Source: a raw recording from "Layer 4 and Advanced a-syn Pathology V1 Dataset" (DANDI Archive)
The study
Alpha-synuclein preformed fibrils, which seed Lewy-like aggregates, were injected into mouse primary visual cortex (V1), and neuronal calcium was imaged there in living mice: layer 4 at 3-6 months after injection, and a second mouse line at a later stage.

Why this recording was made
It is one of many, a spontaneous activity run (not a visual stimulation run) in Scnn1a-Cre:GCaMP8s mouse 1161, 5 months after injection. The file does not say whether this mouse got fibrils or was a control. Two-photon imaging of GCaMP8s, targeted mainly to layer 4 excitatory neurons; it brightens when they fire and does not label aggregates. Left: fluorescence, fixed contrast. Right: same field, dF/F above each pixel's 30th percentile in this clip, black 0% to white +70%; fine speckle is noise, embossed edges are tissue motion. Excerpt of 59.6 s, 150 frames, from raw frames 996-1595 of 3000 at 10 Hz; four raw frames averaged per frame (0.4 s), so faster events are blurred. Rigidly aligned, smoothed, downsized; bleaching not corrected. Scale not recorded; view may be rotated or mirrored. Not chosen for its content, so it may be uneventful.

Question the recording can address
What spontaneous activity, if any, do labelled neurons in this field show over the minute, and how is it distributed in space and time?

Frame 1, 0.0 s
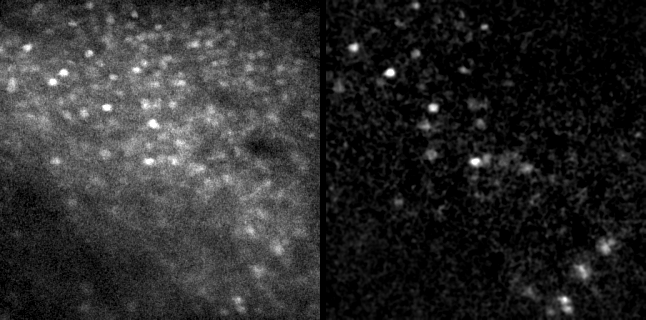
These are mostly layer 4 excitatory neurons of mouse V1, the cells that receive much of the thalamic visual input and pass it to other cortical layers. When one fires, voltage-gated channels admit calcium, GCaMP8s binds it and brightens, and the signal fades as calcium is cleared, so a single spike or short burst appears as a brief glow of the cell body. With no stimulus being delivered, firing should reflect recurrent cortical drive, ongoing thalamic input and the animal's arousal. The run asks how such activity is distributed. Fibril-seeded alpha-synuclein could alter it, but this mouse's treatment is unknown and aggregates are unlabelled.

The network is already active, but sparsely. Roughly a dozen or more somata stand above their own baselines, a few strongly, while most labelled neurons stay near theirs. Active cells are scattered through the densely labelled band, with another loose group at its far end, where neurons are fewer. Brightness alone is not activity: some of the brightest somata show little dF/F, probably because of high indicator expression or sustained calcium. The weakly labelled territory beside the band may lie outside layer 4 or be optically shadowed, and the dark patch within the band is probably a blood vessel. One frame cannot show whether the active cells fired together.

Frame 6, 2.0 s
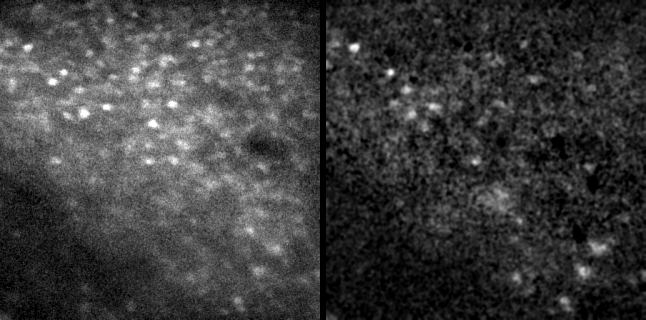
The first set of active neurons is winding down, each at its own pace, so they do not behave as one synchronous ensemble. The strong soma low in the dense band and its neighbour higher up fade over about 2 s, whereas the cell at the band's near edge stays bright. In other work a GCaMP8s response to a single spike fades within about a second, so these longer glows probably reflect bursts or continued firing. The loose far-end group also dims unevenly.

From 1.6 s a weak rise spreads through much of the band, with a hazy patch beyond the fading soma, and by 2.0 s a few somata in the upper band stand out anew. Broad neuropil signal would fit shared input recruiting many axons and dendrites, perhaps with a change in arousal. However, dark pits appear beside cells and some far-end somata look displaced, so tissue movement or a slight focus shift could explain part or all of it.

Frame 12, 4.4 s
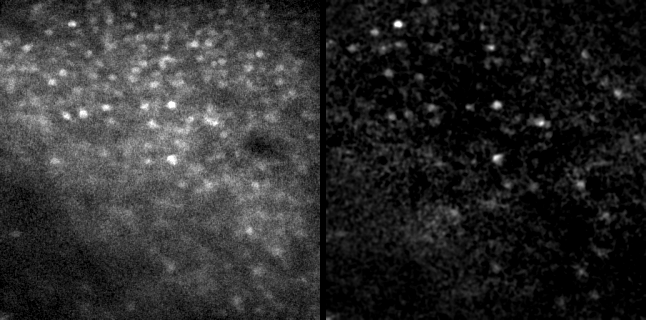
Activity passes to a largely different set of neurons, so the network stays sparse while its active members change within about 2 s. The near-edge cell that had stayed bright fades by about 2.8 s, and the far-end group dims. A mid-band soma rises from 2.8 s, is strongest around 3.2-3.6 s and is still raised at 4.4 s. A cell at the band's outer edge and another beyond the vessel brighten by 3.6 s. A lower-band soma follows at 4.0-4.4 s, beside a neighbour that was active earlier and has since faded. These staggered onsets, without a clear travelling order, suggest that each cell probably reaches threshold on its own mix of recurrent and thalamic input.

The diffuse rise of 2.0-2.4 s ebbs by 2.8 s and returns at 3.2-4.0 s, first in the sparsely labelled tissue beyond the band and by 4.0 s across the band as well, then largely subsides by 4.4 s while several somata stay bright. Somatic and diffuse signals therefore separate. The haze may be neuropil activity, but the vessel lumen brightens with it, so some of the light comes from outside the plane, and shifting dark patches near the vessel still allow a focus change.

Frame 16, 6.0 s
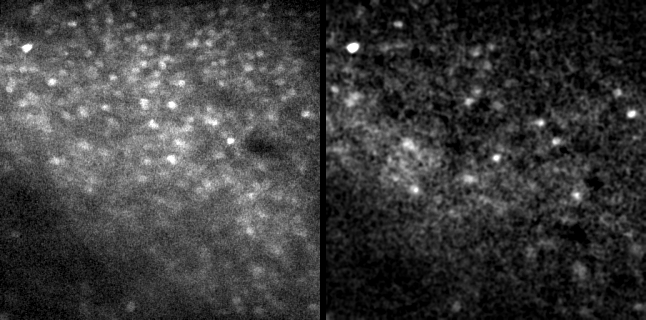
The network passes through a lull, then enters a fresh, partly coordinated bout that mixes new cells with returning ones. At 4.8-5.2 s the diffuse signal falls below its usual baseline and only a few somata keep a fading glow, so shared drive was probably low. The upper-band soma near the field margin is the same near-edge cell that was bright at the start and faded by 2.8 s. It rises again through this lull and jumps by 5.6 s to the strongest response of the interval, holding to 6.0 s, as a burst would.

Diffuse signal returns abruptly at 5.6 s, strongest along the band's border with the weakly labelled territory. By 6.0 s somata brighten within that patch and at scattered sites, including beside the vessel and at the far margin, while the lower-band soma active at 4.4 s revives; the number of clearly raised somata about doubles in 0.4 s. Haze and many somata rising almost together favour common input over purely independent firing. In layer 4 of barrel cortex, shared ongoing input depends on recurrent cortical activity more than on thalamus (PMC5027246), so a local source is as plausible as an arousal-linked one. Dark pits beside a patch soma at 5.6 s and around the far-end group at 6.0 s mean movement may contribute.

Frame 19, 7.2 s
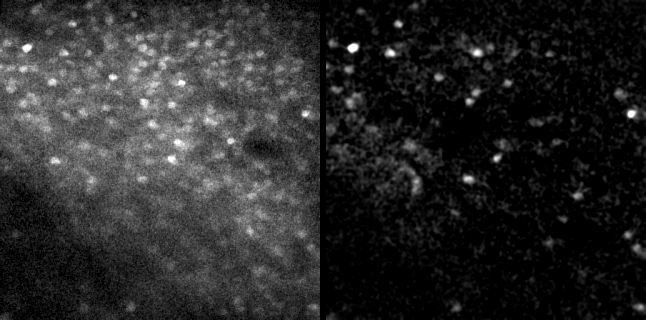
The shared, diffuse part of the bout decays within about a second while individual neurons keep firing or clearing calcium, and recruitment continues, moving into the upper band. Haze along the border of the weakly labelled territory thins steadily from 6.0 to 7.2 s, and two somata beside the vessel weaken by 6.4 s. The lower-band soma and one beyond the vessel peak around 6.4-6.8 s and then weaken. The strong upper-band soma has now stayed high for over 1.5 s and a far-margin cell for over 1 s, which suggests continued spiking. New upper-band somata emerge at 6.8-7.2 s, as the haze falls, so clearly raised cells become more numerous rather than fewer. A brief common input may have started the bout, with local recurrent drive probably extending it.

Within the fading patch, activity passes between two touching neurons: the soma lit at 6.0 s dims as its immediate neighbour, nearer the band, brightens by 6.8 s. A thin curved process runs from that second cell toward the band at 6.8-7.2 s, faint in raw fluorescence as well as in dF/F. It is probably the cell's active dendrite, although a small focus shift could have brought it into view.

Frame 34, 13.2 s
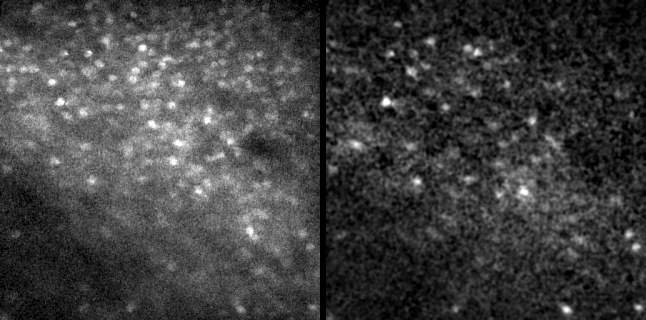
The bout grows into a sustained period of high participation: roughly thirty tracked neurons are clearly raised around 8.0 s and twenty or more for most of the time to 13.2 s. Diffuse activity is at first regional. At 8.0 s it is strongest in the upper band and past the vessel, has largely gone by 9.6 s, rises again at 10.8 s, and climbs from 12.4 s to a broader maximum at 13.2 s. The strong field-margin soma falls steadily from about 9 s to under a third of its peak by 10.4 s, ending its long bout. In the trough around 9.6-10.4 s a few mid-band somata near the vessel brighten with little haze, and one of two adjacent upper-band neurons peaks at about 12.0 s after its partner was already active. Neighbours thus differ in timing, as expected if each probably weighs its own synaptic inputs.

At 13.2 s haze spreads widely, strongest around a newly bright lower-band soma, while a distant upper-band soma and one at the far margin also light up. Shifting common drive is plausible, though a bright streak beside the vessel again suggests movement.

Of the two touching border neurons, the one nearer the band stays active throughout, long after its neighbour has faded, so its spiking probably continues.

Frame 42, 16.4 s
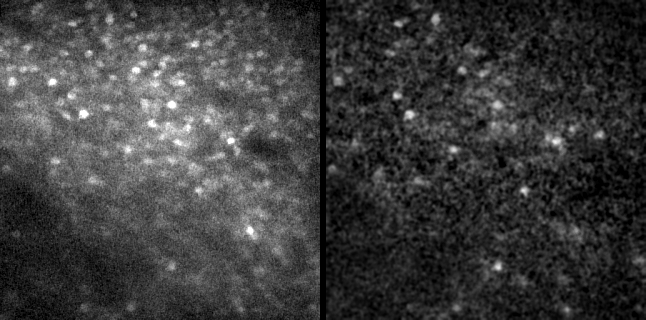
The shared signal does not collapse after 13.2 s but stays elevated with irregular dips, while the set of active neurons turns over beneath it. Diffuse signal drops by about a quarter at 13.6 s, recovers by 14.0 s, eases to a shallow dip at 15.2 s, and is high again at 15.6 and 16.4 s. The lower-band soma at the centre of the 13.2 s haze stays bright, dips at 14.4 s and recovers by 14.8-15.2 s as the diffuse signal declines. Renewed spiking, probably driven by that cell's own inputs, explains this better than slow calcium clearance. The strong upper-band soma fades over about a second as a nearby cell peaks at 13.6 s.

Fresh recruitment accompanies the 15.6 s rise: several somata brighten in that frame, including one of two neighbouring upper-band cells, whose partner strengthens by 16.4 s. Somata and haze rise together within the 0.4 s resolution, much as they did at 5.6-6.0 s, so common input is plausible again, while the staggered neighbours show that each cell still sets its own timing.

The vessel-side streak of 13.2 s now accompanies a persistently raised soma, so movement alone is less convincing. The thin extension at 15.2 s could be a dendrite, or the vessel edge shifting.

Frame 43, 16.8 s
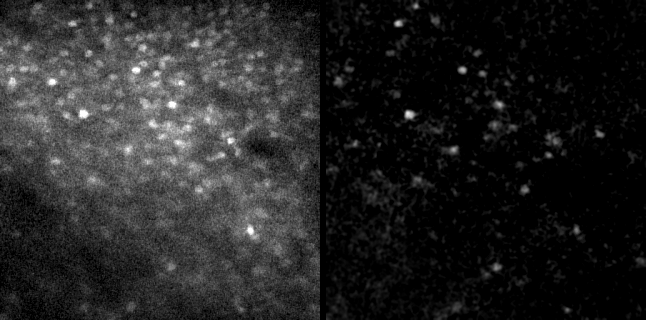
The diffuse signal drops abruptly within 0.4 s, ending the long period of high haze, while a scattered minority of neurons stay bright. Less shared synaptic drive could quieten the neuropil, but the fall is almost field-wide: in raw fluorescence the band and far end drop slightly below their usual baseline, the weakly labelled territory falls back to its own, and the vessel lumen darkens in step. Fine labelled structure also dims, so an axial shift of the tissue or another optical change probably adds to any silencing. Blood volume is a weaker candidate, since in GFP-labelled V1 apparent changes at running onset average only about 1% (PMC12119086), against roughly 15% here.

Somatic changes are therefore more informative where neighbours diverge. Of the two adjacent upper-band neurons recruited in turn, one stays strong while the other almost disappears, as does another soma near the field margin; the vessel-side soma weakens and spreads. Rapid calcium clearance or loss of focus could explain these losses. The persistent cells, including one higher in the band, probably have continued spiking or slowly clearing calcium.

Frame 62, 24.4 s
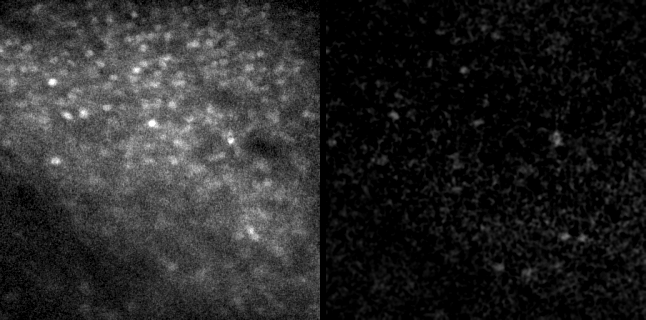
The network enters its most sustained quiet so far, and activity passes between individual neurons rather than building into another shared bout. From about 18.4 to 20.4 s the diffuse signal stays below baseline and only a handful of somata are clearly raised. The strong upper-band soma is still bright at 18.0 s, fades by 19.2 s, and its close neighbour is brighter by 20.8 s; both are raised at 23.2 s before dimming. The far-end group shows a similar exchange: one soma peaks near 18.0-18.4 s, then weakens as another rises by 20.8-22.0 s. Such alternation probably reflects partly separate inputs to neighbouring cells.

Diffuse signal recovers only modestly at 20.8-21.6 and 23.2 s, to less than half of its level near 16 s, and is nearly absent at 22.0 s, when another upper-band soma is at its strongest, so strong somatic firing does not need a broad neuropil rise. By 24.4 s only weak somatic signals remain, mainly far-end haze and a revived vessel-side soma.

One mid-band soma regains very high raw fluorescence by 19.2-20 s with only a modest dF/F, which it keeps for several seconds. Its baseline must be high; renewed sustained firing or refocusing could explain the return.

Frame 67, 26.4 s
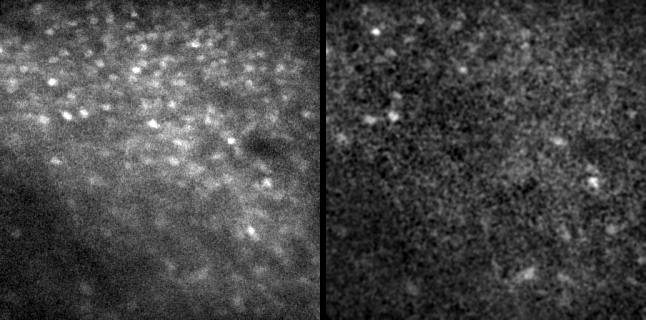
The network leaves its lull gradually: a few neurons become active first, then the diffuse signal spreads. On the side of the band away from the vessel, a soma already active in the previous interval revives by 25.2 s and a close neighbour joins by 25.6 s, while most of the field is still near baseline. By 26.0 s both are strong and an upper-band soma has joined. The haze builds over 25.6-26.4 s, a cell-first order unlike the near-simultaneous starts at 5.6 and 15.6 s. Early local firing may help recruit the wider network, or these cells may simply respond first to slowly rising common input.

The vessel-side soma stands out at 26.0 s and less so against the haze at 26.4 s, while a previously quiet cell beyond the vessel switches on, so individual timing persists within the bout. In raw fluorescence the haze is nearly uniform at 26.4 s: the band, far end, weakly labelled territory and even the vessel lumen all brighten by about a fifth, although the dF/F panel, which damps dim pixels, makes the weak territory look spared. Neuropil signals in mouse V1 are coherent over at least 200 µm (PMC5519560), and their light can spread into a lumen, so shared neuropil activity fits, but so would an optical or focus change.

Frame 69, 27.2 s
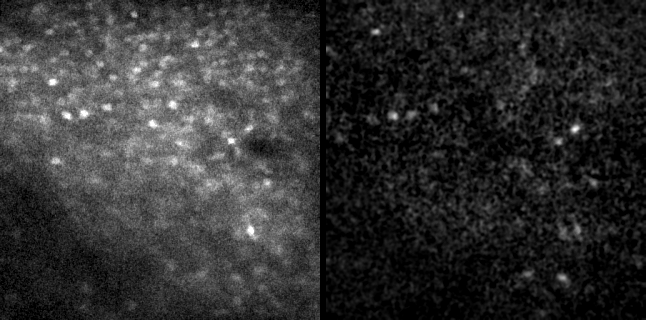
The bout's shared component wanes within about 0.8 s, yet individual neurons are still being recruited. Diffuse signal drops sharply by 26.8 s and is well under half its peak at 27.2 s, as expected if common synaptic drive waned. In that falling phase, a previously quiet soma at the vessel's edge jumps within 0.4 s to the strongest response in the field, then starts to dim, which fits a brief burst. Its established vessel-side neighbour stays only modestly raised, while the cell beyond the vessel fades steadily.

Handover between neighbours recurs. One far-end soma weakens as another brightens, and among the cells away from the vessel, one fades, its partner persists and two more rise weakly by 27.2 s. Residual recurrent excitation or cell-specific inputs probably sustain this late firing.

The paired arcs flanking the lower-band soma, which changes little at its centre, more likely reflect slight movement than two newly active cells.

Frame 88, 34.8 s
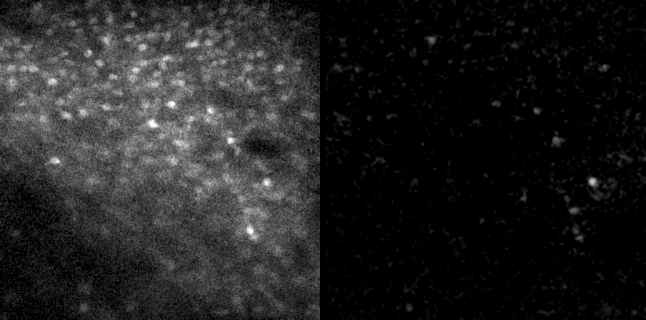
The network goes through further shared rises, then falls into a quiet about as deep as those near 19 and 22 s, with single neurons outlasting the common signal. By 28.4 s haze again fills much of the band and the weakly labelled territory, while the vessel-edge soma that flared by 27.2 s has faded; it fires again around 29-30 s. The haze then thins unevenly, ebbing near 31.6-32.0 s and returning by 33.2 s, yet the persistent soma away from the vessel stays bright through 33.2 s, too long for slow calcium clearance, so it probably keeps spiking. Its close neighbour brightens again around 30.4-31.2 s, an upper-margin soma jumps at 28.8 s and stays high for seconds, and two upper-band somata join by 31.6-32.0 s.

By 33.6 s the haze has collapsed, but a soma near the far side of the upper band is newly strong and the cell beyond the vessel is near its highest. By 34.8 s that cell is the clearest survivor. Waning common drive, perhaps with lower arousal, would explain this. Raw fluorescence dips in the vessel and the weakly labelled territory as well as in the band, so an optical or focus change may deepen the apparent silence.

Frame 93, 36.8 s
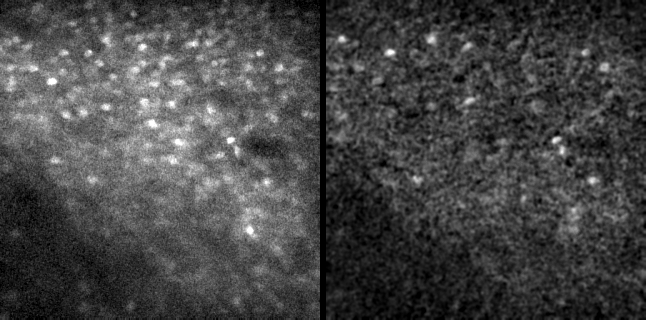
The network climbs out of its quiet in two steps: scattered neurons are recruited over about a second, then a shared rise follows. Diffuse signal partly returns by 35.2 s, along with a soma at the border of the weakly labelled territory that peaks near 36.0 s and then fades. By 35.6 s several well-separated upper-band somata are bright. They stay raised through 36.4 s although the haze around them drops almost to nothing, so their spiking probably continues on their own inputs.

At 36.4 s haze persists lower in the band and toward the far end, so the diffuse signal can be regional; uneven drive or a tilt in focus could explain that. The established vessel-side soma is joined by a second neighbour at the vessel's edge, not the one that flared at 27.2 s, and both stay raised.

At 36.8 s haze jumps within 0.4 s, this time across the whole field, including the weakly labelled territory. Somata on the far side of the upper band appear, and the cell beyond the vessel, dim at 36.0-36.4 s, revives. This suggests renewed common input, but fine labelled structure brightens nearly in proportion to the haze and dark pits flank some cells, so movement or an optical change contributes.

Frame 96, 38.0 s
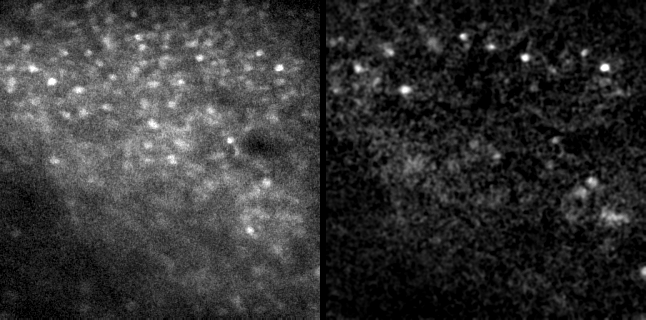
The shared rise proves brief, and activity shifts to individual neurons, mainly in the upper band. Diffuse signal falls sharply by 37.2 s and keeps thinning, while two somata on the band's far side jump to the field's strongest responses. One weakens by 38.0 s, but its neighbour stays high, so it probably keeps spiking. Another upper-band soma climbs stepwise from 37.2 to 38.0 s, as accumulating spikes would produce, and three more stand out clearly by 38.0 s. Common input may have primed these late cells, with recurrent excitation or their own inputs then driving them.

The vessel-side pair shuts down unevenly: the vessel-edge cell is nearly gone by 37.6 s, while its partner fades more slowly. Beyond the vessel, the established soma stays raised, gains an active neighbour, and a nearby diffuse patch strengthens.

At 38.0 s weak haze persists toward the weakly labelled territory while the upper band's background is very low. Regional drive could explain this, but the vessel again looks darker and rounder, so a focus or blood-volume change may contribute.

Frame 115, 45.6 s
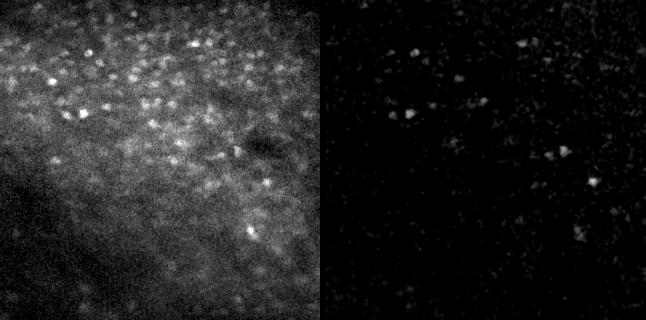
Activity falls and partly recovers several times, and the active cells change almost completely. By 38.8-39.6 s the diffuse signal has collapsed, yet several upper-band somata remain raised, one near the field margin fading only slowly until about 44 s. As haze returns at 40.0-41.6 s, a group of mid-band cells appears at 40.4 s, followed by a tight upper-band trio at 41.6 s, as expected if clustered neurons share some input. The haze collapses again at 42.4 s.

At 43.2 s nearly all these somata are weak while moderate haze has returned, the converse of earlier cell-only firing. Axons or dendrites of cells outside this plane could supply it. The strongest cell is then isolated, at the field margin beside the weakly labelled territory, firing for a second time after a burst at 40.4 s. Haze falls below baseline by 44.4 s and, after a brief return at 45.2 s, again at 45.6 s, leaving modest somatic signals, including a pair on the band's near side. Lower drive would fit, though an optical or focus change may deepen the troughs.

The cell beyond the vessel stays raised throughout, too long for one burst, so it probably fires repeatedly. Beside the vessel, the established soma gives way to its vessel-edge partner, active at 45.6 s.

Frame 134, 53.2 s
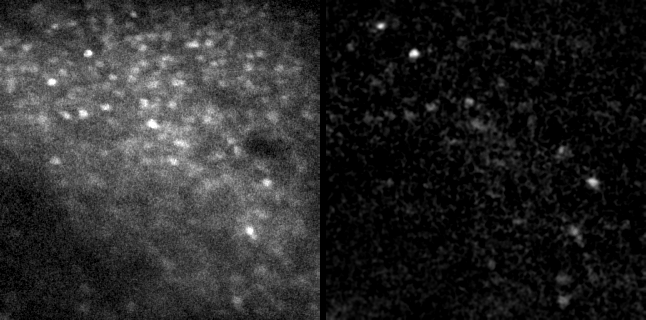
Activity passes between small groups of neurons without a strong shared bout. The near-side pair weakens by 46.8 s, but one member is bright again at 48.0 s, so it probably fires anew. By 49.6 s a compact mid-band trio takes over, as neighbours sharing recurrent or thalamic input might. Its members then fade unevenly: one of the upper two still stands out at 52.0 s after its partner has dimmed.

From 50.4-50.8 s a soma near the upper field margin appears, and an upper-band neuron, weakly active earlier, strengthens. Both remain high at 53.2 s, which suggests continued spiking. A far-end soma jumps at 50.4 s and fades slowly, while the cell beyond the vessel fluctuates but never falls silent.

Weak diffuse signal peaks near 47.6, 49.6 and 52.0 s. Between the last two, at 50.8 s, it reaches the lowest level so far, just as these new cells are firing, so low shared signal does not prevent individual neurons from being recruited. As in earlier rises, raw fluorescence changes together in the band and the weakly labelled territory, which fits widespread neuropil drive but also slight focus or optical changes.

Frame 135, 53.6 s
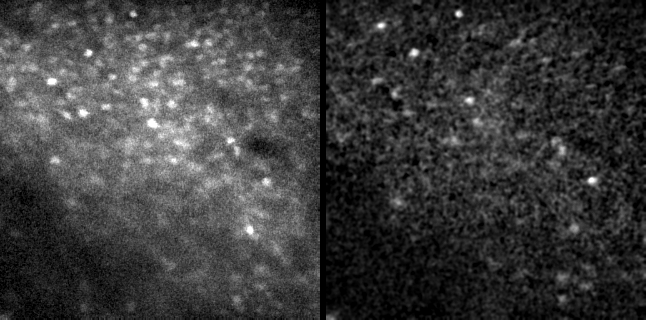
The tissue's diffuse signal rises almost everywhere within 0.4 s, but the only strong new response is one neuron's. A soma at the upper field margin, near baseline at 53.2 s, abruptly joins the brightest cells in both raw fluorescence and dF/F, as a burst would. The other margin soma, its upper-band neighbour and the cell beyond the vessel stay high, probably still spiking. One mid-band soma strengthens modestly, and a second vessel-side soma emerges beside one already raised.

A sudden common input could lift the neuropil and recruit these cells together. The rise is as even as those at 26.4 and 36.8 s and, as then, reaches the weakly labelled territory, so evenness alone does not rule neuropil out. However, fine labelled structure brightens in the same proportion as the haze, and slightly displaced somata and a dark pit beside a bright spot appear in the upper band. Tissue movement or another optical change probably explains part of the haze, and perhaps the faint new soma near the weakly labelled territory and the exchange among far-end cells.

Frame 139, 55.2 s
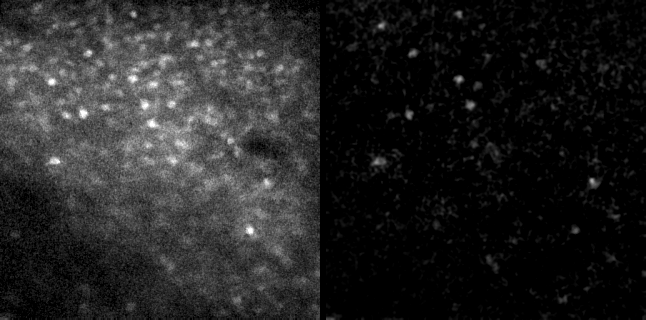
The shared signal wanes over about 1.5 s while activity hands over to a few mid- and upper-band neurons. A near-side mid-band soma jumps by 54.0 s, peaks around 54.4-54.8 s as the haze thins, and falls sharply by 55.2 s, which fits a short burst. Two adjacent upper-band somata join by 54.4 s; one persists as its partner fades, so these late cells probably run on recurrent or cell-specific input. The vessel-side pair peaks at 54.0 s and is almost gone by 54.8 s, and the cell beyond the vessel dims too.

The soma near the weakly labelled territory strengthened at 54.0 s before fading, so it was more likely a real transient than the movement suggested earlier.

By 55.2 s haze is nearly absent, and most surviving somata are weaker. Reduced common drive fits, but raw fluorescence also falls broadly and a newly bright near-border soma looks cut off along one edge, so movement or refocusing may contribute.

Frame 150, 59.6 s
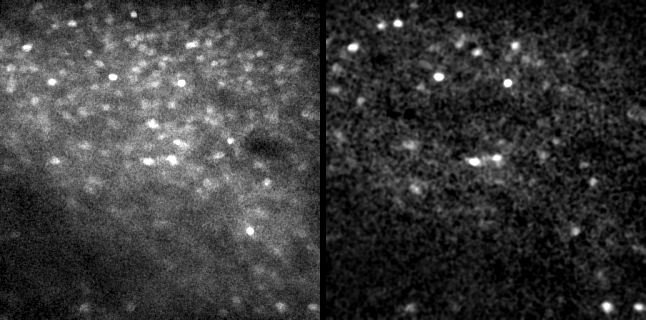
The network leaves its trough through individual neurons and one local patch, and a broad signal returns only later. By 56.0 s the soma near the upper field margin that was strong at the start and at 5.6-9 s jumps again and stays strong through 58.8 s, too long for one brief spike. Two lower-band neighbours that fired in turn early in the clip now emerge together from local haze at 56.0 s and strengthen while that haze clears, so they probably share recurrent or thalamic input this time. The haze of 56.0-56.4 s is confined to the band while the far end and weakly labelled territory lie below baseline, which makes local neuropil activity more likely than an optical change. One upper-band soma climbs over 55.6-56.4 s and then holds. Another rises weakly, then jumps by 58.8 s, as a far-end pair becomes strong. The near-border soma that looked cut off at 55.2 s stays raised through 58.0 s, so it was probably truly active.

By 59.6 s additional upper-band somata join a diffuse rise that reaches weakly labelled tissue, so common drive could recruit them but an optical contribution is possible. Two previously bright near-side somata decline steadily to below baseline by 59.6 s; because frequent firing raised their baseline, this is probably silence.

Over the minute, activity is sparse and scattered, with changing membership and intermittent shared rises; it cannot reveal whether synuclein pathology is involved.

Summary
Layer 4 excitatory neurons integrate thalamic and recurrent cortical input; when they spike, calcium enters and GCaMP8s brightens. Without visual stimulation, this network stays active but sparse: at any moment a scattered minority of somata rises above baseline, and the active set changes within seconds. By 4.4 s most cells active at 0.0 s have been replaced. Participation then varies over the minute. A coordinated bout at 5.6-6.8 s recruits many cells, about thirty of 125 tracked sites are clearly raised near 8 s, and participation stays fairly high until about 16.4 s before the longest quiet, at 18.4-20.4 s. Smaller bouts follow, for example from 26, 37 and 56 s. Diffuse signal, probably partly neuropil, rises intermittently (5.6-6.0, 8.0, 12.4-16.4, 26.4, 28.4, 36.8 and 53.6 s) and falls to low points near 22.0, 34.8, 38.8, 42.4, 45.6 and 50.8 s. Individual neurons often outlast it, as at 38.0-39.2 s, or precede it, as near 25 s. Shared drive probably biases recruitment, while cell-specific and recurrent inputs set each neuron's timing.

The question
The movie answers this partly. Spontaneous activity is clear: compact somata brighten in both raw fluorescence and dF/F throughout. It is spatially scattered, mostly in the densely labelled band, with smaller groups at the far end and beside the vessel. In time it is intermittent and staggered, with no evident travelling wave. One bout is synchronised beyond chance: at 6.0-6.4 s about fifteen tracked somata switch on, against at most ten in 99% of time-shuffled versions. The haze is less certain. It changes almost together in the band, the weakly labelled territory and the vessel lumen, and two other recordings of this dataset, one from another mouse, show the same. Coherent neuropil (PMC5519560) with light spreading out of focus fits, but movement or another optical change could contribute; blood absorption alone is typically far smaller (PMC12119086). The haze at 6.0, 8.0 and 56.4 s is regional and so the best candidate for local neuropil. Averaging over 0.4 s hides spike order. Without known treatment, labelled aggregates or a control, the movie cannot test a synuclein effect.

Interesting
First, some neurons rejoin the active set. The near-edge soma of the upper band is strong at 0-2.4, 5.6-9 and 56-59.6 s, and the active sets of 5.6-9 s and 57-59.6 s share at least seven cells, somewhat more alike than time-shuffled traces predict (about 3% chance, but the windows were chosen after looking, and a shared focal plane could contribute). A preferred ensemble is possible, not established; test all 3,000 frames against shuffled traces.

Second, the cell beyond the vessel is quiet for about 25 s, switches on at 26.0 s and stays raised for nearly all the rest of the clip, while most neurons fire in bouts of a few seconds. A lasting change in its input, sustained firing or a small shift bringing it into focus could explain this. The switch is clear, its cause is not; imaging several depths with a calcium-independent marker would separate these.

Third, one upper-band soma stays bright in raw fluorescence throughout yet has little dF/F. High expression, sustained calcium or steady firing could explain it. The pattern is clear, its cause unknown; targeted electrical recording, then post-mortem phospho-synuclein staining, could distinguish activity and reveal any aggregate.

